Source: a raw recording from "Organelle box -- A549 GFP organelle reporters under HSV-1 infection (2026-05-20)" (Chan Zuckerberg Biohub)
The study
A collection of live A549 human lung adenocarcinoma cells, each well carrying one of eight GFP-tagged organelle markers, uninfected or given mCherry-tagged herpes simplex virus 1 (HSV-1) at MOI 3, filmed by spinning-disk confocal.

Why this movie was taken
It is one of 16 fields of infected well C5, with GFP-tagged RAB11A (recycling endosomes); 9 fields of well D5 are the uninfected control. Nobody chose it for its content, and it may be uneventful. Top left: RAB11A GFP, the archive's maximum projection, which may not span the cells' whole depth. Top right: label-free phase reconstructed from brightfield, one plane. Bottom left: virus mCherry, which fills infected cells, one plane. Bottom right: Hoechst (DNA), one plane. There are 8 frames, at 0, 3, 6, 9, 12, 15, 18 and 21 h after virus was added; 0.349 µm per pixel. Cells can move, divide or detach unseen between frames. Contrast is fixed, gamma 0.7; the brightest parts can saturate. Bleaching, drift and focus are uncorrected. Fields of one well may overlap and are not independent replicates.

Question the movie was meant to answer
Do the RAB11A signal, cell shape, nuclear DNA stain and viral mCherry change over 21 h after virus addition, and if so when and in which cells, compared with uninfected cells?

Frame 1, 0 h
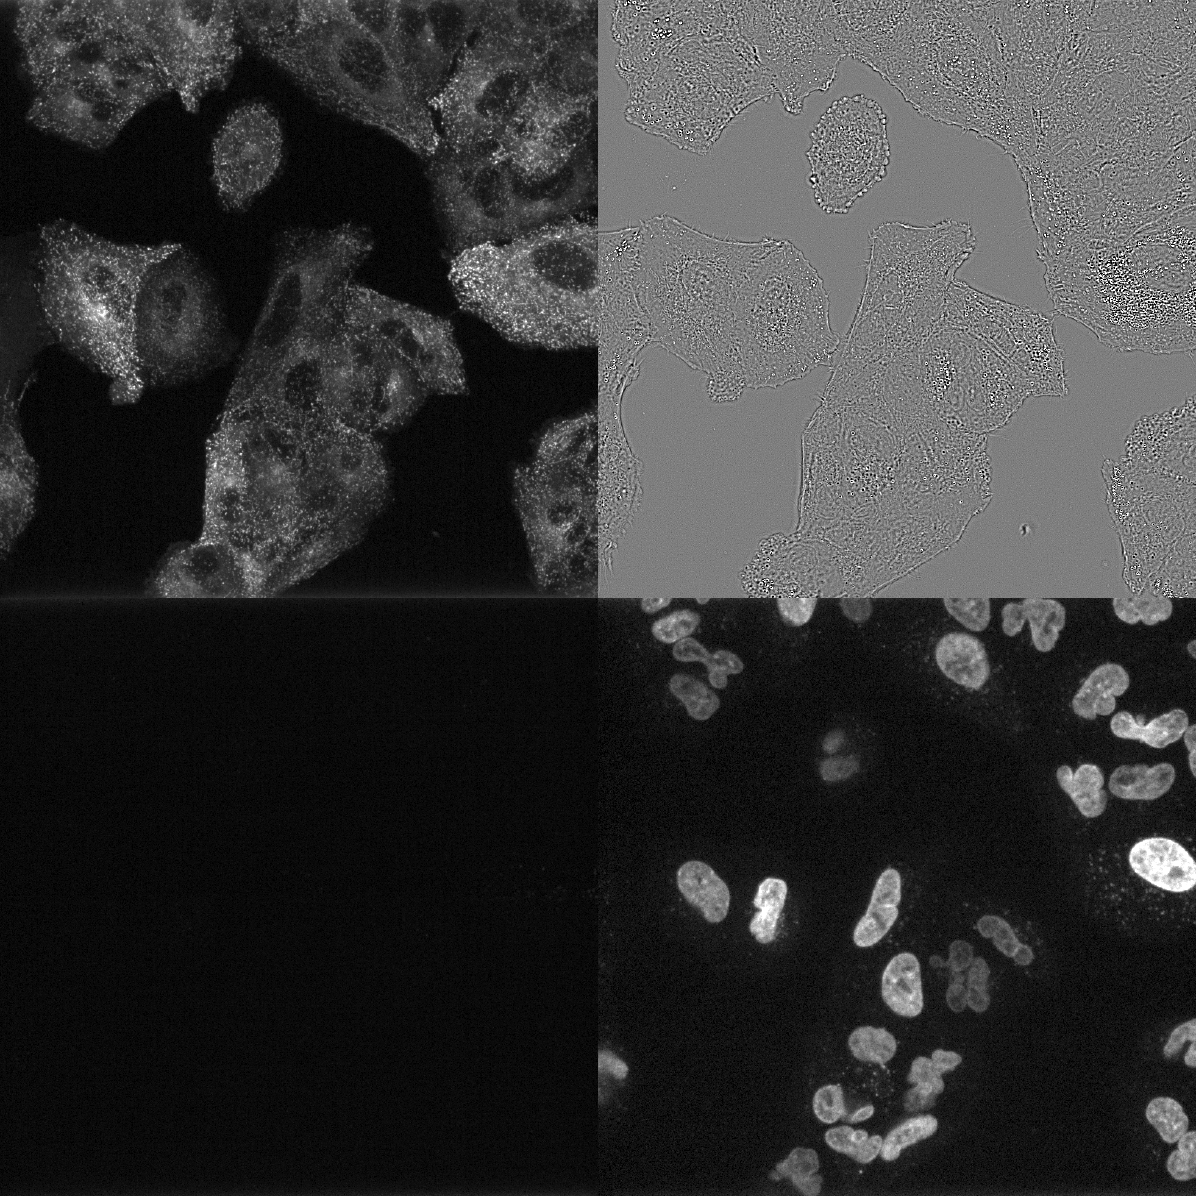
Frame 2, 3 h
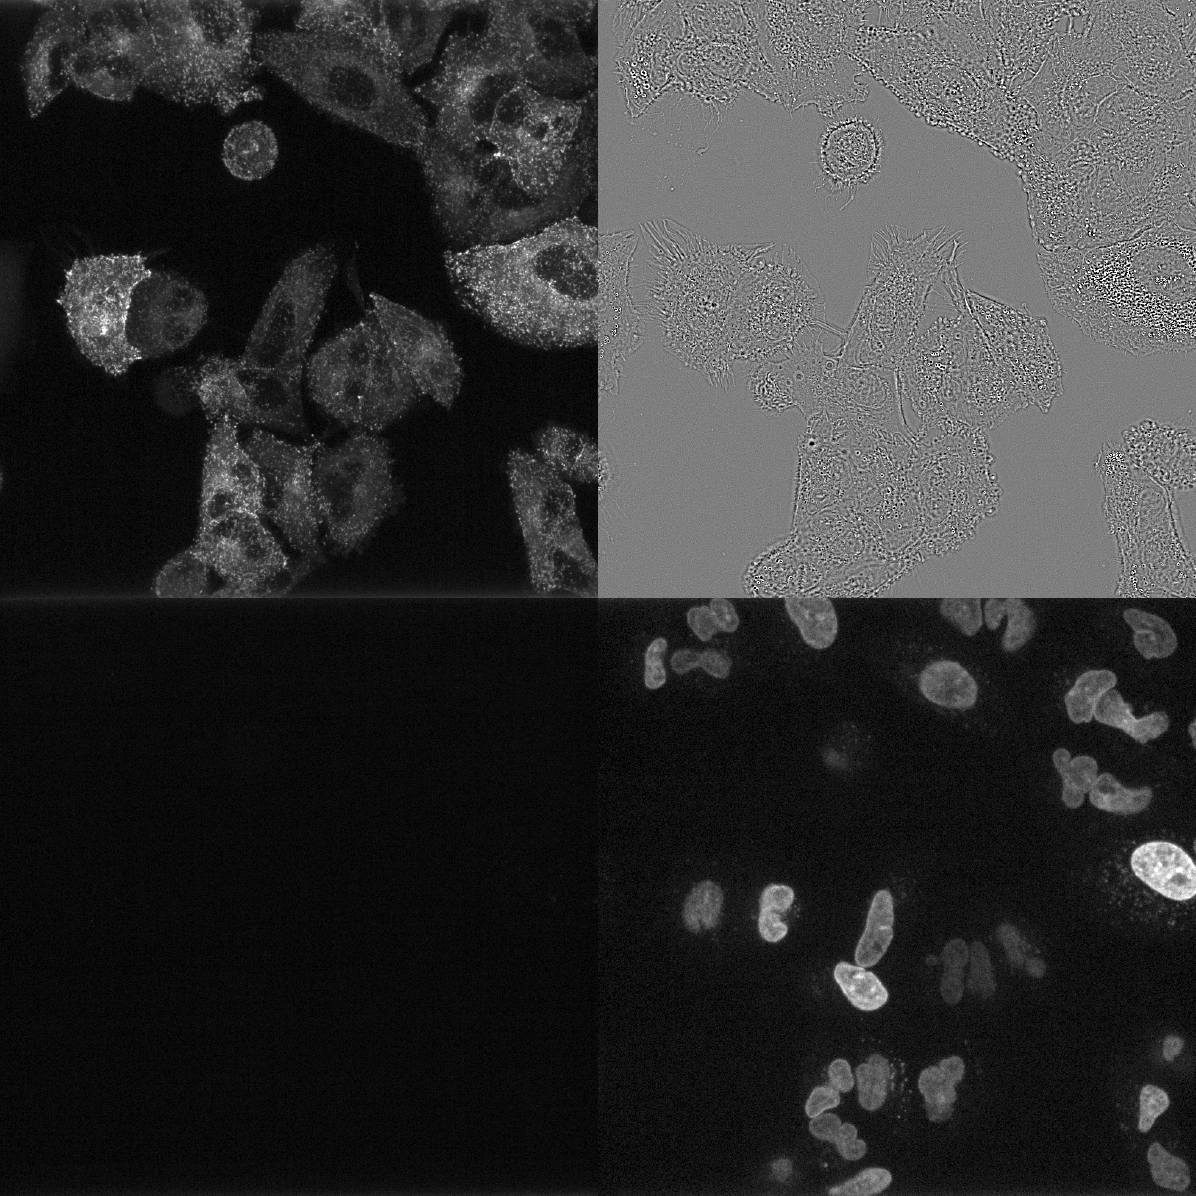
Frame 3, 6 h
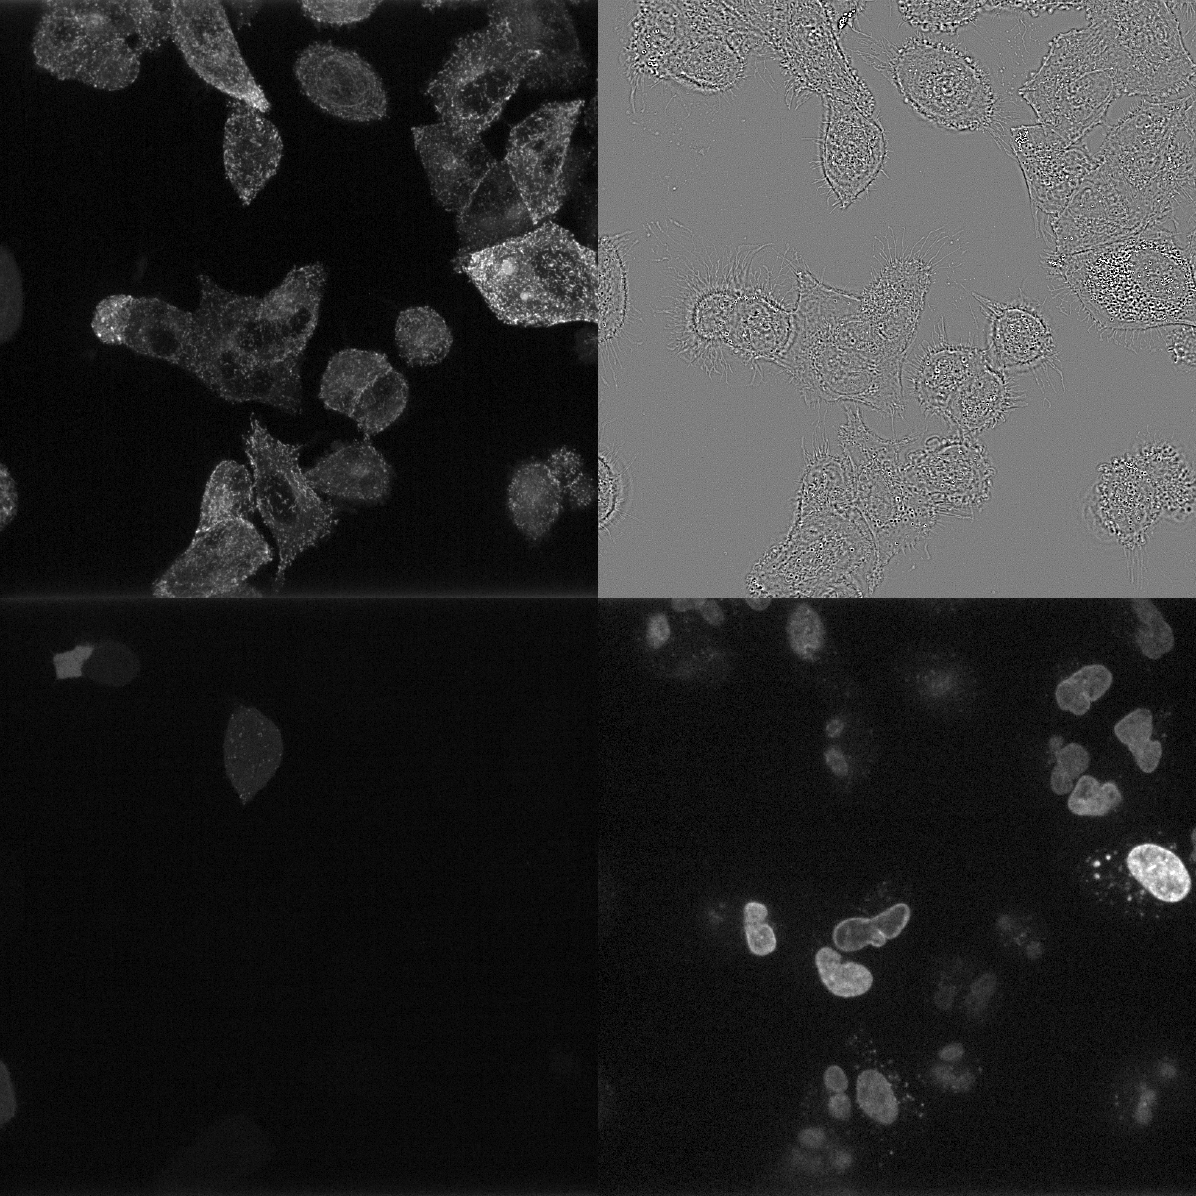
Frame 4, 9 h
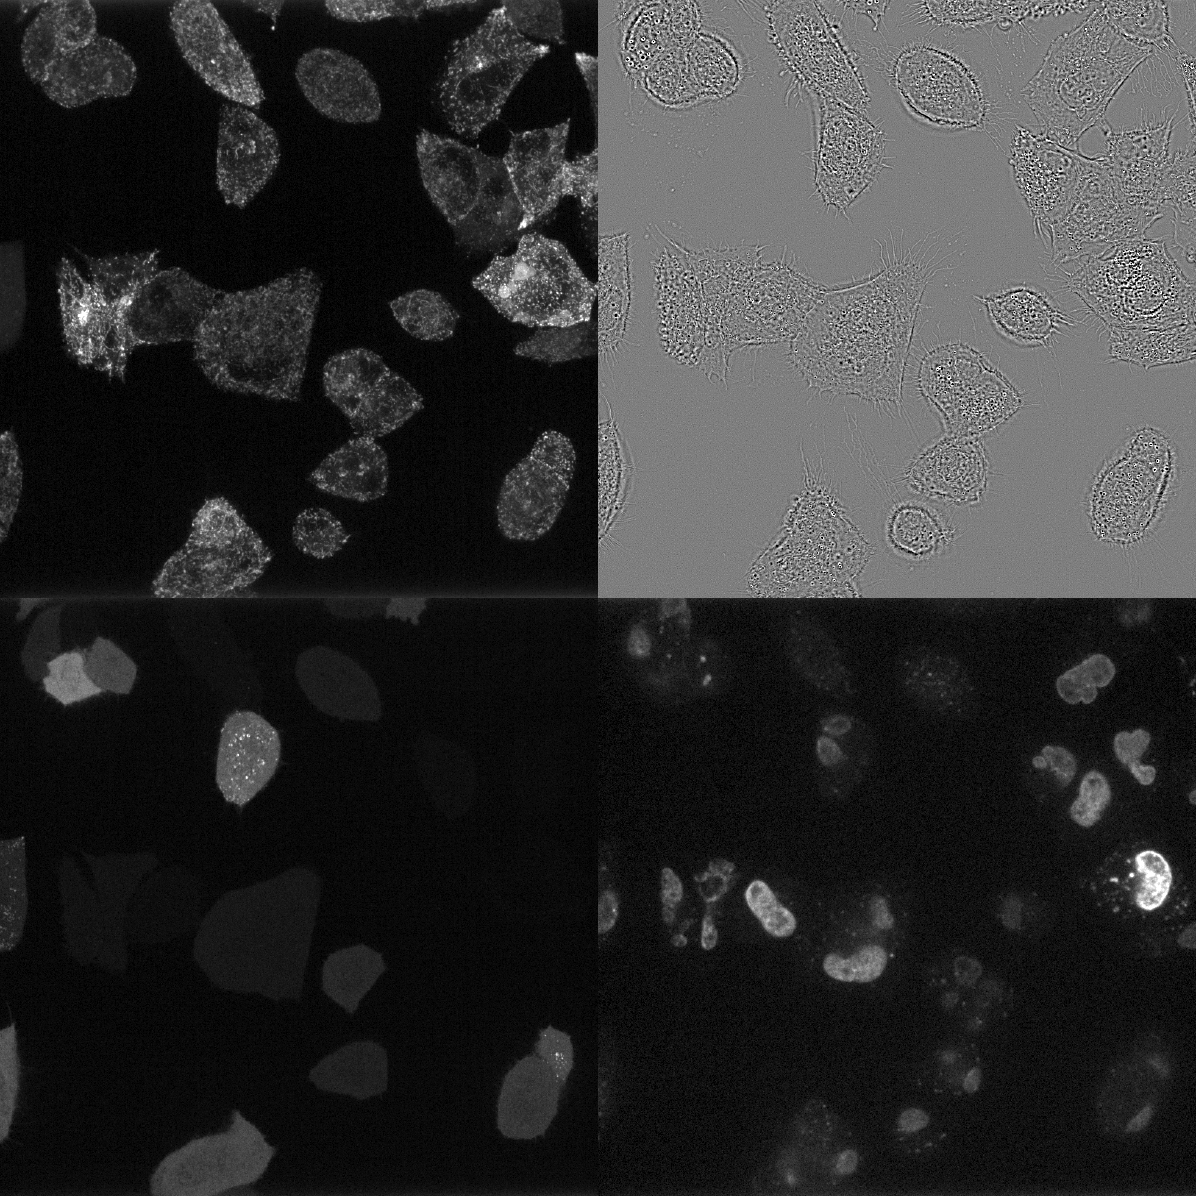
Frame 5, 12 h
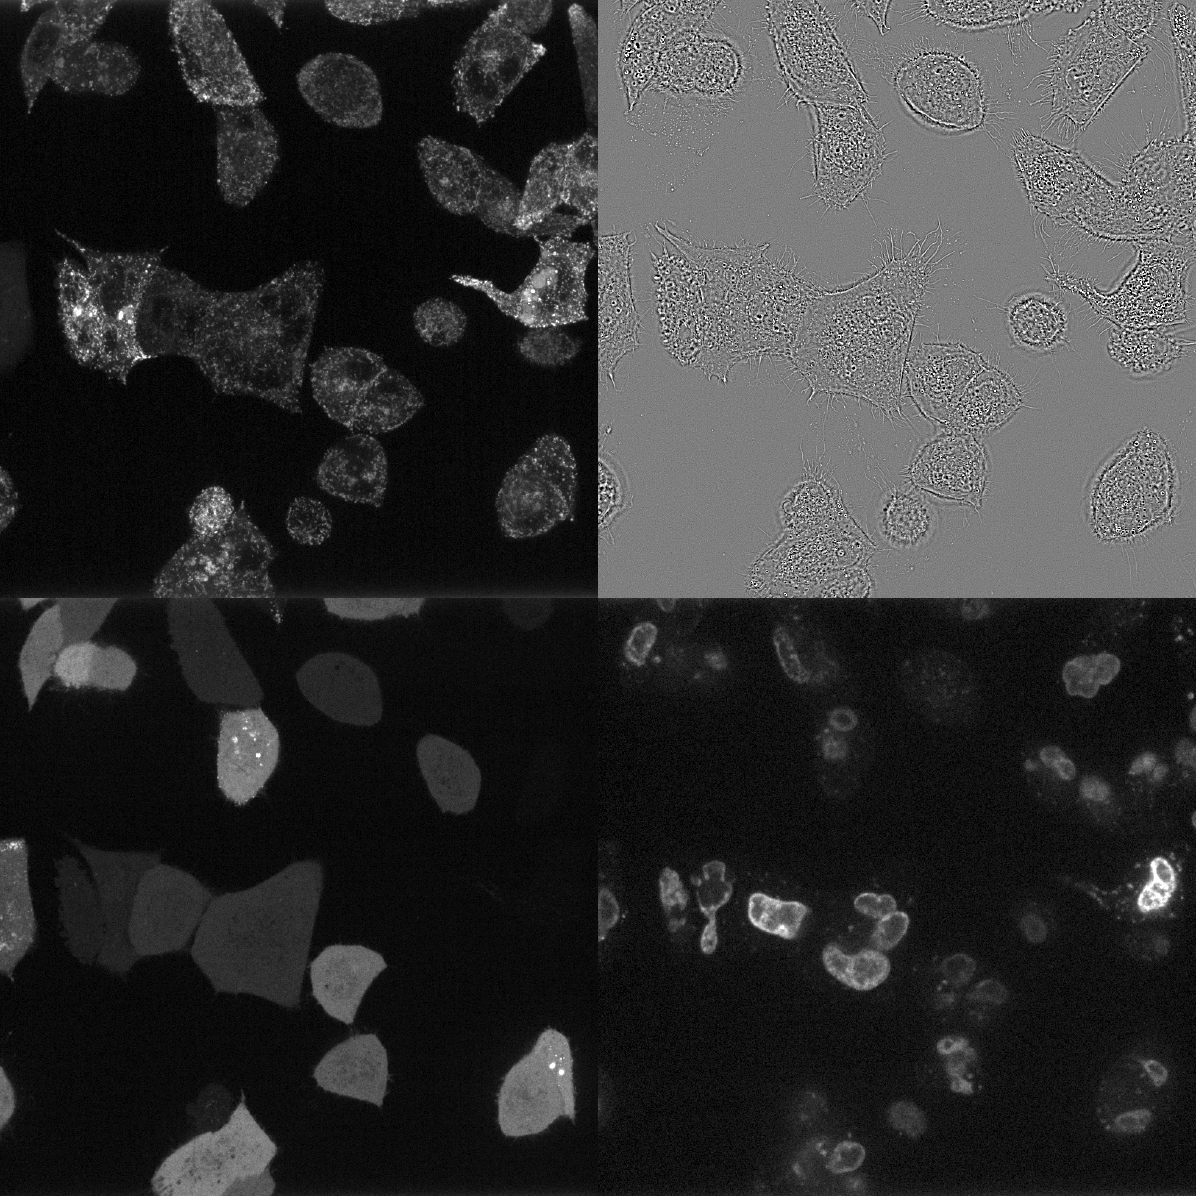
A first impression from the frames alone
The reversible contraction of the left cell may have been mitosis after virus addition, giving sisters with divergent viral expression. Seen: this cell shows one clear nucleus at 0 and 3 h, is a small phase-bright cap at 6 h with no clear nucleus in the Hoechst plane, and re-spreads by 9 h as two cleft-separated cells with separate nuclei. Both start with faint mCherry; the inner one then climbs strongly while the outer one stays dim and narrows. Inference: the cap could be mitotic rounding rather than virus-driven retraction, and the pair would be sisters sharing an inoculum history but differing in expression. In other work HSV-1 often restrains cell-cycle progression, so division with later expression would be notable. A second cell hidden at 0 h is not excluded.

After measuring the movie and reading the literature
Cell splits after virus addition; daughters diverge
One lung cancer cell given herpes virus probably divided, unseen, between 3 and 9 hours later, and its two presumed daughters, equally dim in viral signal at first, ended about 3.5-fold apart, a gap also seen between some other infected cells here.

The question was whether a RAB11A-bright cell that shrank at 6 h and returned as a pair at 9 h had divided after HSV-1 was added, and whether its daughters then differed in viral expression. No mitotic plate was caught and descent was not followed between the 3 h frames, so division is inferred, from one event.

What is seen supports it. At 0 and 3 h the cell has one smooth nucleus, one RAB11A focus and no internal border. At 9 h two bright cells occupy the same ground, each with its own focus and nuclei, and an mCherry step marks their border from 12 h. Summed RAB11A shows no gain, as a newcomer might have brought. Nuclear area is only roughly conserved and in-plane Hoechst varies with focus, so neither proves division. I put division at about 80%; a hidden or arriving cell is the main rival.

The first reader's argument from shape fails. The dim neighbour rounded at 6 h too, kept an interphase nucleus and re-spread as one cell. GFP-covered area falls in 4 of 4 infected fields and rises in 2 of 2 controls, and other rounded cells lose Hoechst from the plane. Lobed, bridged nuclei suggest imperfect segregation, but a control mitosis also gave lobed daughters within 3 h, so virus need not be blamed.

Divergence is real in this pair. They start similar at 9 h (14.5 outer, 11.3 inner) and end at 88 and 313. The inner nucleus is hollow with a bright rim from 12 h, when mCherry still nearly matches, while the outer stays filled. That argues against the single mCherry plane producing everything, though thickness may contribute. Across infected cells 36-37% of pairs differ by more than 3.5-fold, but only 4 of 28 close pairs do: large for neighbours, not exceptional. The inner cell also converges on its non-sister neighbour; leak is possible, but RAB11A stays distinct. Cause is untested.

Mitotic figures were seen in 2 of 2 control fields and clearly in 0 of 4 infected fields, one well each. In print, Drayman and colleagues saw 14% of infected cells divide after reporter onset, 70% of these with no further expression, and a commentary inferred that often one daughter would continue. I found no paper measuring confirmed sisters; none accompanies the dataset. What is left as new is one presumed pair. Minute-scale imaging with a histone marker and many sister pairs against matched neighbours would settle it.

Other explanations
1. A second RAB11A-bright cell hidden at 0-3 h or arriving by 9 h (about 13%). For: 3 h gaps, single DNA plane, cell near the left edge. Against: no border or second nucleus at 0-3 h, no gain in RAB11A sum, no close donor.
2. Nuclear fragmentation or cell tearing without mitosis (about 4%). For: lobed, fragmented nuclei. Against: two separate cells, each with DNA, a RAB11A focus and stable spreading to 21 h.
3. A binucleate cell that separated (about 3%). Against: one smooth nucleus at 0-3 h; overlap out of plane not excluded.
For the divergence: (a) chance or unequal genome share: mechanism untested. (b) Optical or thickness effect of the single mCherry plane: may contribute, unlikely alone, as both nuclei lie in the plane, the pair were similar at 9 h and DNA pattern differs from 12 h. (c) Inner cell gaining mCherry by leak or fusion with its partner (about 10%): they converge (118/179 to 313/332) but RAB11A stays apart, 83/32. (d) Reinfection of one cell: cannot be tested.
Lobed nuclei: present in the infected well at 0 h and in controls, so not attributable to virus.

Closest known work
Nearest: PMC5676043 (Drayman 2017, opened as passages and one long section). Live single-cell HSV-1 imaging; 14% of infected cells divided after viral reporter expression began, and 70% of the divided cells showed a slope not different from zero afterwards. Same: division after HSV-1 addition and effects on later expression. Differs: another reporter system, 12 h tracking; in the passages read, sisters are not compared; here mCherry was undetectable until after division. Left as new: one presumed sister pair followed to 21 h.
PMC5750403 (commentary, passages): suggests viral genomes may miss daughter nuclei and that on average half of mitoses leave one of two daughters supporting expression. Same: sister divergence anticipated. Differs: inference, not sister data; here both daughters express, unequally.
PMC10374626 (passages): links HSV-1 heterogeneity to cell state, with mitotic cells removed; cites Lomonte and Everett 1999 on Vmw110 inhibiting mitosis, not opened.
PMC6570482, PMC10901367 (abstracts only): HSV-1 infection varies strongly between single cells.

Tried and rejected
My first comparison with random pairs alone (36% above 3.5-fold) understated the divergence; close pairs gave 4 of 28. 'Nuclear area conserved' weakened to 'roughly', as it varies with threshold. Rim/centre at 9 and 12 h in a check failed on broken masks; redone with hulls, and 9 h stays ambiguous. Summing Hoechst in one box merged nuclei with partner halo. A first condensed-object filter missed control mitoses and was discarded; the contrast detector catches them (D5_7 6, 15, 18 h; D5_3 9, 12, 15 h) but also returns interphase nuclei, so tiles were judged by eye and raw counts are not used. GFP sum at 6 h is not comparable (rounded cell, maximum projection). The 0 h bleb was rejected as a hidden cell. Missing in-plane nucleus rejected as a mitosis marker. Object counts (D5_7 29 to 53, D5_3 28 to 45, main 22 to 29, other infected fields falling) split lobes and are only rough.

